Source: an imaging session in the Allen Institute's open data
# Two gratings that the task treats as one, and the interneurons that keep them apart

A mouse learning to report the rotation of a striped pattern needs to know only that horizontal has become vertical, or the reverse. In this session each orientation came in two versions, half a turn apart, and the difference had no bearing on reward. Yet about half of the inhibitory neurons recorded in primary visual cortex distinguished the two horizontal versions, more than distinguished horizontal from vertical. The population was still doing so after the picture had stood unchanged for 20 seconds.

The mouse distinguished them too. Midway through the hour it stopped working for water, but its legs went on answering the screen: one horizontal version was usually followed by a run, the other by sitting still. Those runs exposed a second division among the interneurons. Deep cells were most active in a sprint, while cells just under the cortical surface, which small movements excited, fell quiet again.

## The circuit and the task

Inhibitory interneurons set how strongly, and when, the excitatory cells of cortex can fire. Layer 1, at the surface, holds interneurons that act on the tips of pyramidal dendrites. Below it, parvalbumin cells inhibit cell bodies, somatostatin cells inhibit dendrites, and VIP cells mainly inhibit other interneurons. Other work finds that most classes are only weakly selective for orientation and that subtypes differ greatly in how they follow arousal (Bugeon et al., 2022, Nature).

Here a 16-week-old male mouse expressed the calcium indicator jGCaMP8s across inhibitory classes, so no cell's subtype is known. Two-photon imaging followed 531 cells about 11 times a second, in eight planes 400 µm wide and 38 to 304 µm deep. The cells called deep here therefore lie around the bottom of layer 2/3. Activity is given as ΔF/F, the percentage by which fluorescence exceeds a cell's baseline.

The mouse was head-fixed on a running disc, at the first stage of training in a change-detection task. A grating stayed on the screen for 7 to 63 seconds and then turned by 90°, with no blank between. A lick within a second earned water. There were 234 changes and 30 sham trials with no change.

Taking 0° as vertical, the usual convention, I call the grating at 270° horizontal A and the one at 90° horizontal B. In the published protocol the gratings are stationary black and white bars, each 12.5° wide (Garrett et al., 2020, eLife). A half turn keeps their orientation but can move them, so A and B probably differ in where the light and dark bars fall. That is an inference, because the images themselves were not available.

## The mouse stops reporting changes, but its interneurons do not

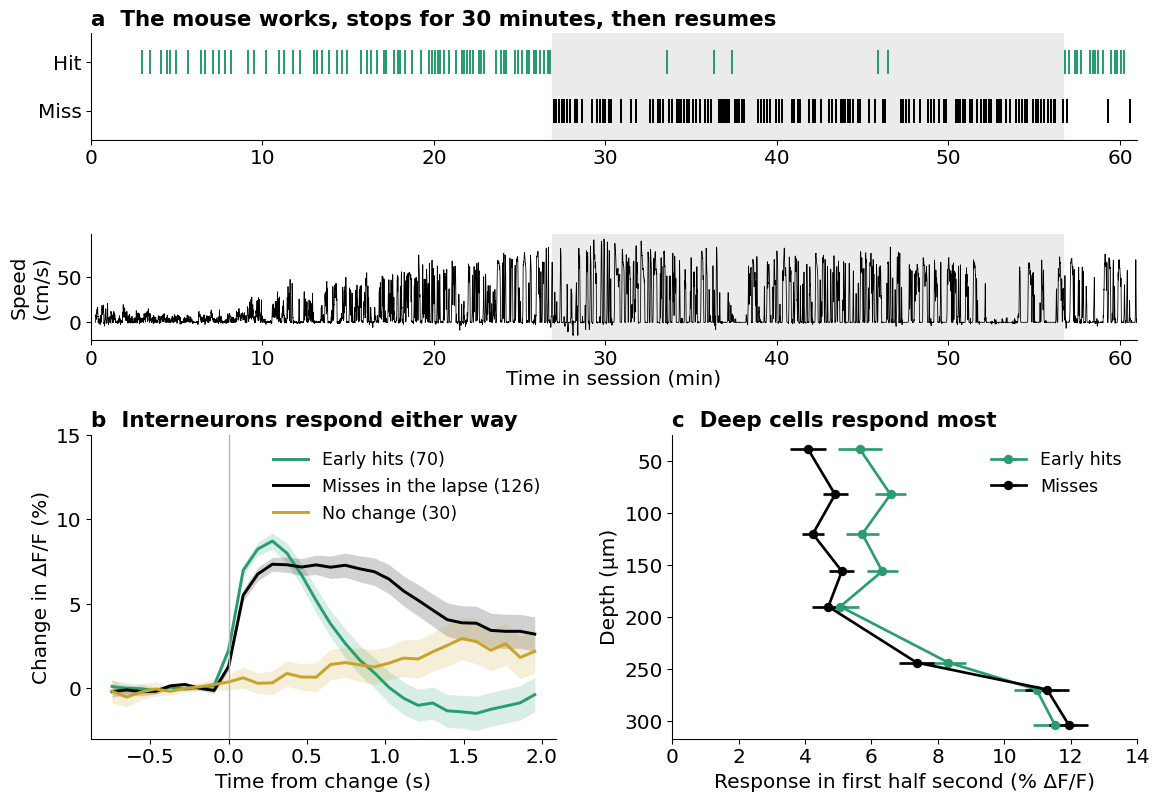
For 27 minutes the mouse caught every change that required a lick, 70 in a row, with a median delay of 0.38 s. It was impatient, cutting 386 of 475 trials short with early licks, but it responded on only 1 of 14 sham trials. Then, after about 0.7 ml of water, it stopped from one trial to the next. Over the following 30 minutes, which I call the lapse, it scored 5 of 131, perhaps by accident, and none of ten free rewards drew a lick within a second. In the last four minutes it came back and scored 15 of 18.

The spout still registered about 1,750 contacts during the lapse, but 96% came during fast running and may not have been licks. They postponed changes until the mouse paused, so only 20 of the 126 misses came during a run, against half of the early hits.

A change excited 436 of the 531 cells (82%). The population rose within about a tenth of a second and peaked near 0.3 s. Over the first half second, cells in the two deepest planes rose by 12% ΔF/F and those in the upper five by about 5%. Only 28 cells were suppressed, and only ten of those dimmed before the surrounding tissue's fluorescence was subtracted.

This burst largely survived the lapse. It averaged 7.6% on early hits and 6.8% on misses, and a readout trained on the working period recognised 113 of the 126 missed changes, with six false detections in as many control windows. Any effect of engagement was small. With running allowed for, the burst was about a tenth smaller on misses, within the variation between trials. The top two planes hinted at more, going from 6.1% on early hits to 4.6% on misses and then 8.1% when the mouse resumed, a recovery that bleaching would not produce. The longer tail on misses in panel b vanished once running was accounted for.

The burst probably reflects the surge of thalamic and local excitation that any new image brings. Since it persisted, the change was still reaching this cortex, and the failure to lick more likely lay in motivation or action.

## Half the interneurons prefer one horizontal grating to the other

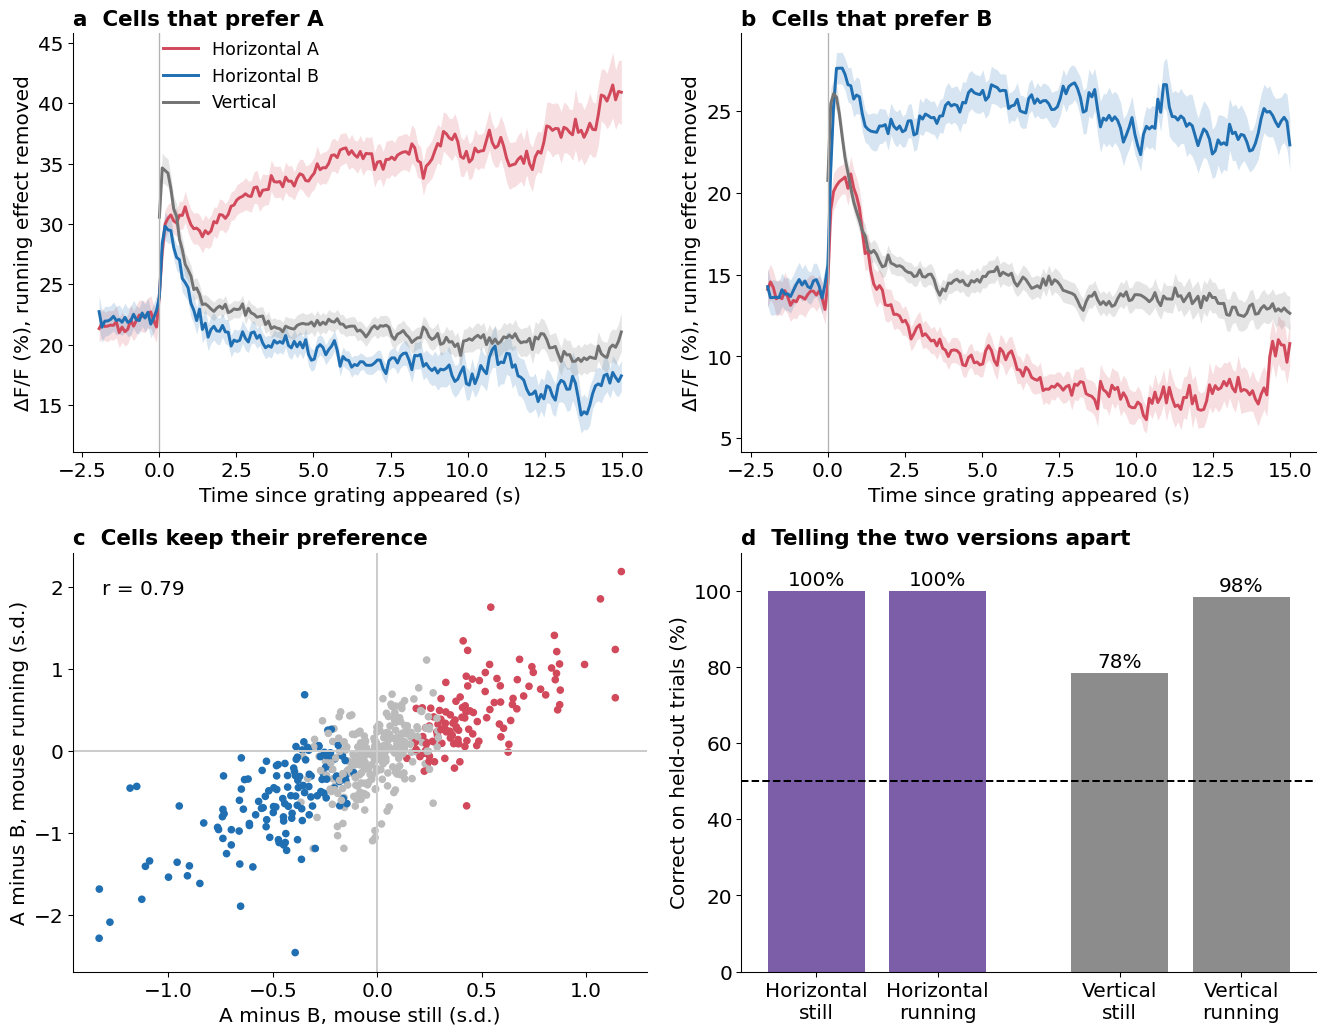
After the burst, the cells settled at levels that depended on what remained on the screen. With the mouse still and the grating more than 2.5 s old, 256 cells (48%) distinguished A from B: 117 preferred A and 139 preferred B. Shuffled labels yielded fewer than one such cell on average. By comparison, about 190 cells distinguished horizontal from vertical, nine in ten of them favouring horizontal.

The two groups are the ends of a continuum, but their responses were large. On trials not used to choose them, and with running allowed for, A cells held 36% ΔF/F under A, 21% under vertical bars and 19% under B. B cells held 25% under B, about 15% under vertical bars and 9% under A. The dip under the opposite grating looks like suppression, but it was not detectable in the uncorrected fluorescence of the resting mouse. Excitation by the preferred grating is the secure part.

The population identified the version in all 79 held-out presentations at rest, and any one plane alone scored at least 91%. Selective cells made up 30 to 35% of the two top planes and 49 to 59% of the others. The preferences were intermingled: cells within 50 µm of each other across the cortical sheet agreed 51% of the time, against 50% by chance. The surrounding tissue did hold a faint map. In the four deepest planes it was 1.6% brighter under A on one side of the field and 0.6% brighter under B on the other, as might be expected if the bars fell on different parts of the cortex's map of visual space.

Running does not explain the difference. Each cell's preference was much the same at rest and on the move (r = 0.79, panel c), and the version could be read with 97% accuracy 0.2 to 0.4 s after it appeared, before runs typically began. A readout trained while the mouse worked was right on 69 of 71 presentations during the lapse. Stray screen light and surrounding tissue are also poor explanations, since neighbouring cells moved in opposite directions and 255 cells were selective in their raw fluorescence.

The likely mechanism is that each interneuron receives an unequal mix of light-driven and dark-driven input from its patch of the visual field. A fixed bar would then give it a steady drive of its own. Weak orientation tuning need not mean that inhibition is indifferent to the image: here the set of active inhibitory cells depended on which image was present.

## The signal lasts as long as the picture, and little longer

Responses to an unchanging image might be expected to fade. These did not. In presentations that lasted long enough, the population still identified A or B in 20 of 21 cases after 20 to 22 seconds.

In fluorescence the signal even grew, mostly under A. Across 39 long presentations, the separation between A and B, summed over both groups of cells, rose from 20 percentage points at 1 to 2 s to 38 points at 12 to 15 s. Some interneurons are known to gain responsiveness over seconds of stimulation (Heintz et al., 2022, Nature Communications). However, spiking inferred from the same traces gave a flat separation, 0.46 standard deviations early and 0.41 late. Steady firing with slowly accumulating calcium could produce the whole ramp, so the evidence supports persistence more than growth.

When vertical bars replaced A or B, the separation fell by more than half within a second and was gone by 3 to 4 s. At 8 to 10 s it had reversed by about a tenth of its former size (p = 0.01), as it would if the recently active cells had adapted. This rebound is uncertain, because it was not significant once movement was fully allowed for. The time spent on one grating also had no bearing on the size of the next burst (rank correlation 0.03). The sustained activity therefore looks like continuing drive from the eye, with little memory of its own.

## The vertical versions separate mainly when the mouse runs

The two vertical gratings were also half a turn apart, but at rest only 14 cells distinguished them. During running above 20 cm/s, with speed and time in the session allowed for, 254 cells did, 210 of them favouring the same version. Held-out accuracy rose from 78% to 98% (panel d above). In the 43 presentations that contained both rest and running, it rose from 81% to 94%, so the population kept a weaker trace of the difference at rest. The horizontal pair was read perfectly in either state.

Running is known to strengthen visual responses in the main interneuron classes (Pakan et al., 2016, eLife), and that may contribute. But greater gain would not by itself explain why only the vertical pair depends so much on it.

My guess is that the eyes are responsible. Head-fixed mice shift their gaze mainly sideways, by some 10 to 20° (Meyer et al., 2020, Current Biology), which is about the width of one bar. A sideways shift leaves horizontal bars where they were on the retina but can exchange light and dark vertical bars. If the eye wanders at rest and takes up a consistent position in a run, the observed pattern follows. One result mildly supports this. In the first 15 minutes, the activity pattern that separates the vertical versions wandered 1.7 times as much within a vertical presentation as within a horizontal one (p = 0.046). Eye position was not available to test the idea directly.

## The direction of a change predicts whether the mouse runs

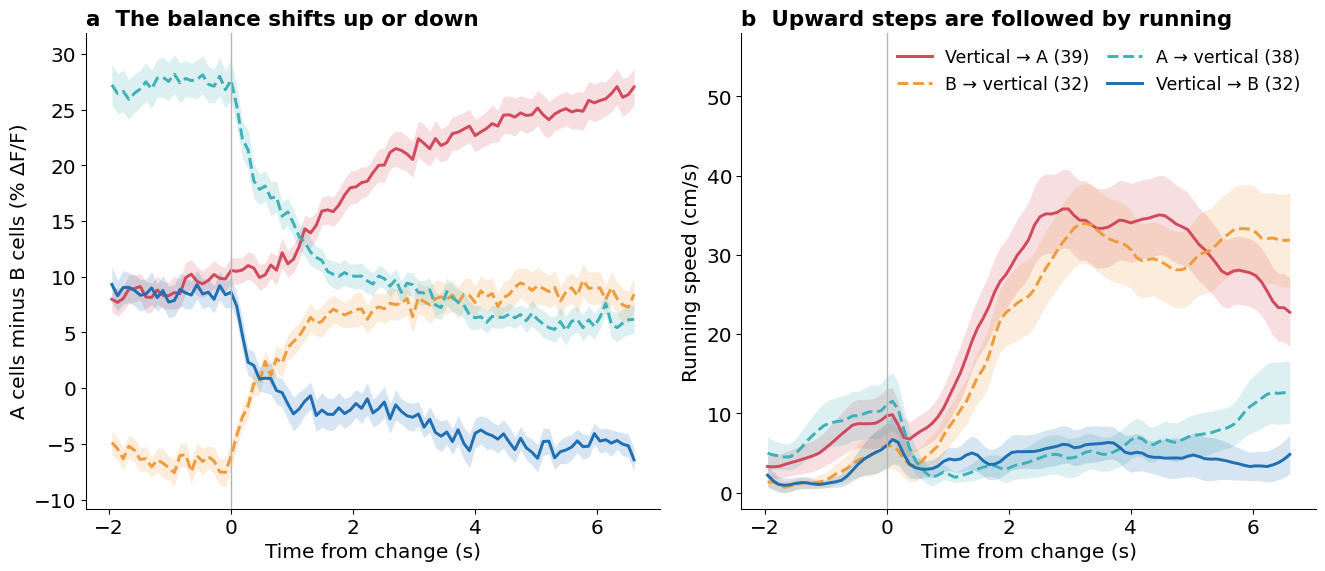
The balance between A cells and B cells puts the gratings in an order: B lowest, vertical in the middle, A highest. Every change is then a step up or a step down (panel a). During the lapse, when most changes found the mouse at rest, running followed the direction of that step (panel b).

When vertical bars gave way to A, the mouse ran on 27 of 39 trials, counting as a run a mean speed above 10 cm/s from 2 to 6.7 s after the change. When they gave way to B, it ran on 4 of 32. Vertical bars themselves had opposite effects depending on what came before. After B they were followed by a run on 22 of 32 trials, and after A on 10 of 38.

Altogether, speed averaged 31 cm/s after upward steps and 6 cm/s after downward ones. Sliding the stimulus sequence against the behaviour never gave a gap much above 8 cm/s, and allowing for the previous ten seconds of running left the effect intact. Runs from rest began a median of 1.3 s after the change. The same bias appeared in the first working period (runs after 17 of 37 upward and 7 of 38 downward steps) and in the last (8 of 8 and 1 of 10).

The mouse was therefore still seeing the changes that it scored as misses. It also ran after 8 of 15 sham trials in the lapse, so downward steps may restrain running as much as upward steps release it.

A plausible guess is that the gratings differ in brightness over some important part of the visual field, with vertical bars giving the average of A and B. Brightening and dimming could then push the animal in opposite directions. Nothing here shows that these interneurons issue the command. Any two groups preferring A and B would yield this ordering, and for a given kind of change their early balance did not reliably predict running. Cortex and behaviour may simply receive the same visual signal.

## A sprint drives deep cells and quiets the surface

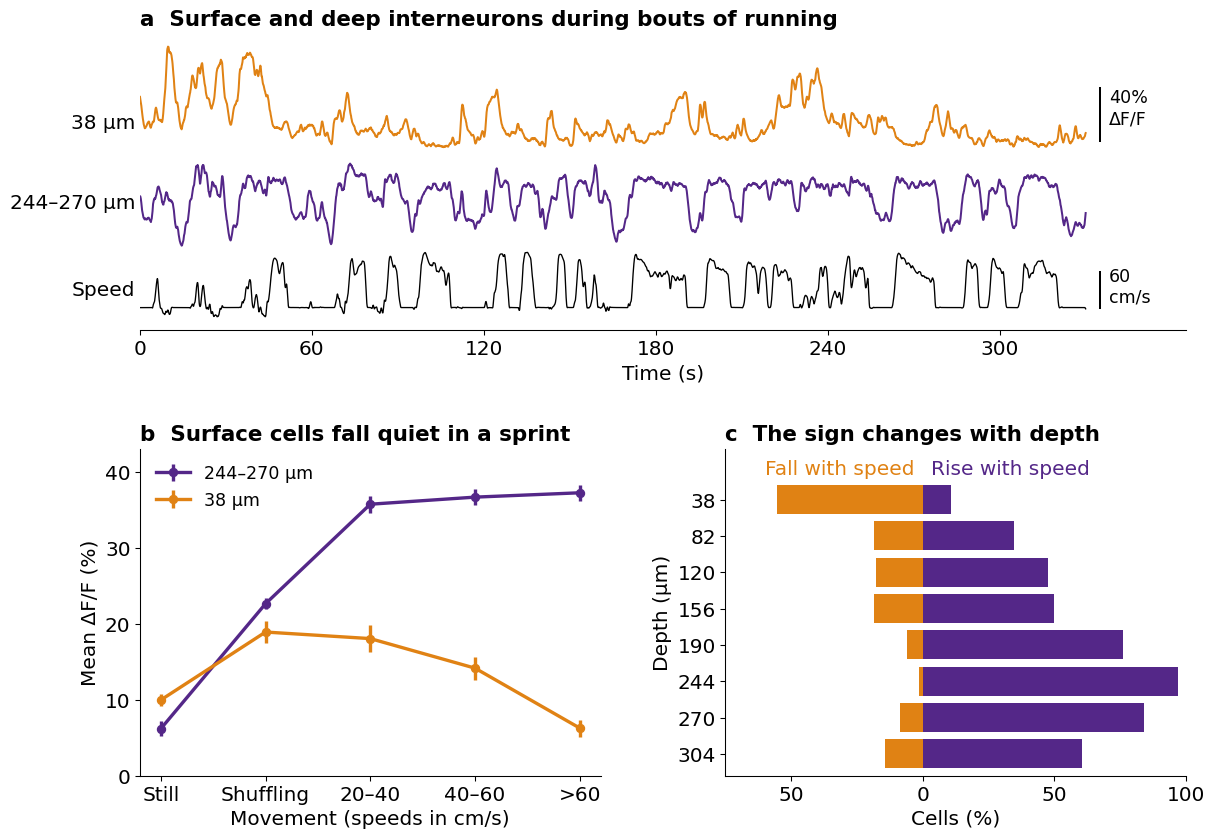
After minute 27 the mouse alternated between rest and runs that often exceeded 60 cm/s. With the grating taken into account, 307 cells rose with speed and 91 fell, and depth sorted them. At 244 to 270 µm, 124 of 137 cells rose. At 38 µm, in layer 1, only 6 of 56 rose and 31 fell. The gradient was not perfectly regular, as the share that rose dropped back to 61% in the deepest plane.

Cells at 244 to 270 µm went from 6% ΔF/F at rest to 23% during small shuffling movements, and levelled off near 37% in a run. Layer 1 cells went from 10% at rest to 19% during shuffling, then down to 6% above 60 cm/s. Of the 56, 51 were less active in a sprint than in a shuffle. The fall appeared under all four gratings and in each of ten successive stretches of the recording.

Brain movement or changes in blood volume could dim the image during a sprint. But between a shuffle and a sprint the layer 1 cell bodies lost about 6% of their raw brightness while the tissue around them lost about 2%, and deeper cells brightened at the same moment. This favours a real fall in activity, though in raw brightness the cells only returned to their resting level.

Other work shows that some neurogliaform cells and putative layer 1 VIP cells are less active during running, while other superficial types are more active (Bugeon et al., 2022). That could account for a fall, but the peak at small movements suggests two opposed influences. Arousal may excite the surface cells until, at speed, inhibition rising from deeper somatostatin cells overcomes it. If so, sprinting changes which cells inhibit the pyramidal dendrites in layer 1. This remains a guess without cell identities, and the deep cells as a whole had already levelled off over the speeds at which the surface fell.

## Surface cells share a slow signal of their own

Stimuli, movement, licks and rewards together predicted 58% of the variance in the mean activity of the three deepest planes, but only 32% in the top three. What remained was more widely shared near the surface, with a median correlation between cells of 0.19 against 0.11 at depth. Surface activity was also slower, with a correlation time of 7 s against 3 s. A diffuse modulatory or feedback input to the upper cortex is a likely source, though without a pupil measurement it cannot be identified as arousal.

Layer 1 cells also produced a late wave, 1.5 to 3.5 s after the change, of 9% ΔF/F on early hits and 1% on misses. It rode on their steady preference for horizontal bars but followed both orientations, standing 9 points above the level a few seconds later under horizontal bars and 7 points under vertical ones. It is tempting to call this a reward signal. But hits also made the mouse break off its running to drink, and allowing for movement halved the wave. The 15 hits at the end, which drew half as many licks, produced no separate second peak. Reward, drinking and the movements that go with them cannot be told apart here.

Only 38 seconds were recorded outside the task, before and after it, presumably with no grating on the screen. The pattern of correlations between cells in those seconds resembled that of the task (r = 0.43), though less closely than equally short stretches with a grating did (0.53). Some of the shared activity therefore seems not to need the stimulus, and may follow the mouse's movements, which continued.

## What this session adds

In this one mouse, inhibitory cells carried a brief and widespread response to change, a lasting and cell-specific response to the image, and a movement signal that held through a sprint at depth but collapsed in layer 1. The visual signals continued whether or not the mouse worked for water. The main open question is what physically separates A from B. Bar position on each cell's receptive field is the simplest answer, but a broader difference in brightness, with the pupil response that would follow, could contribute to both the sustained activity and the running.

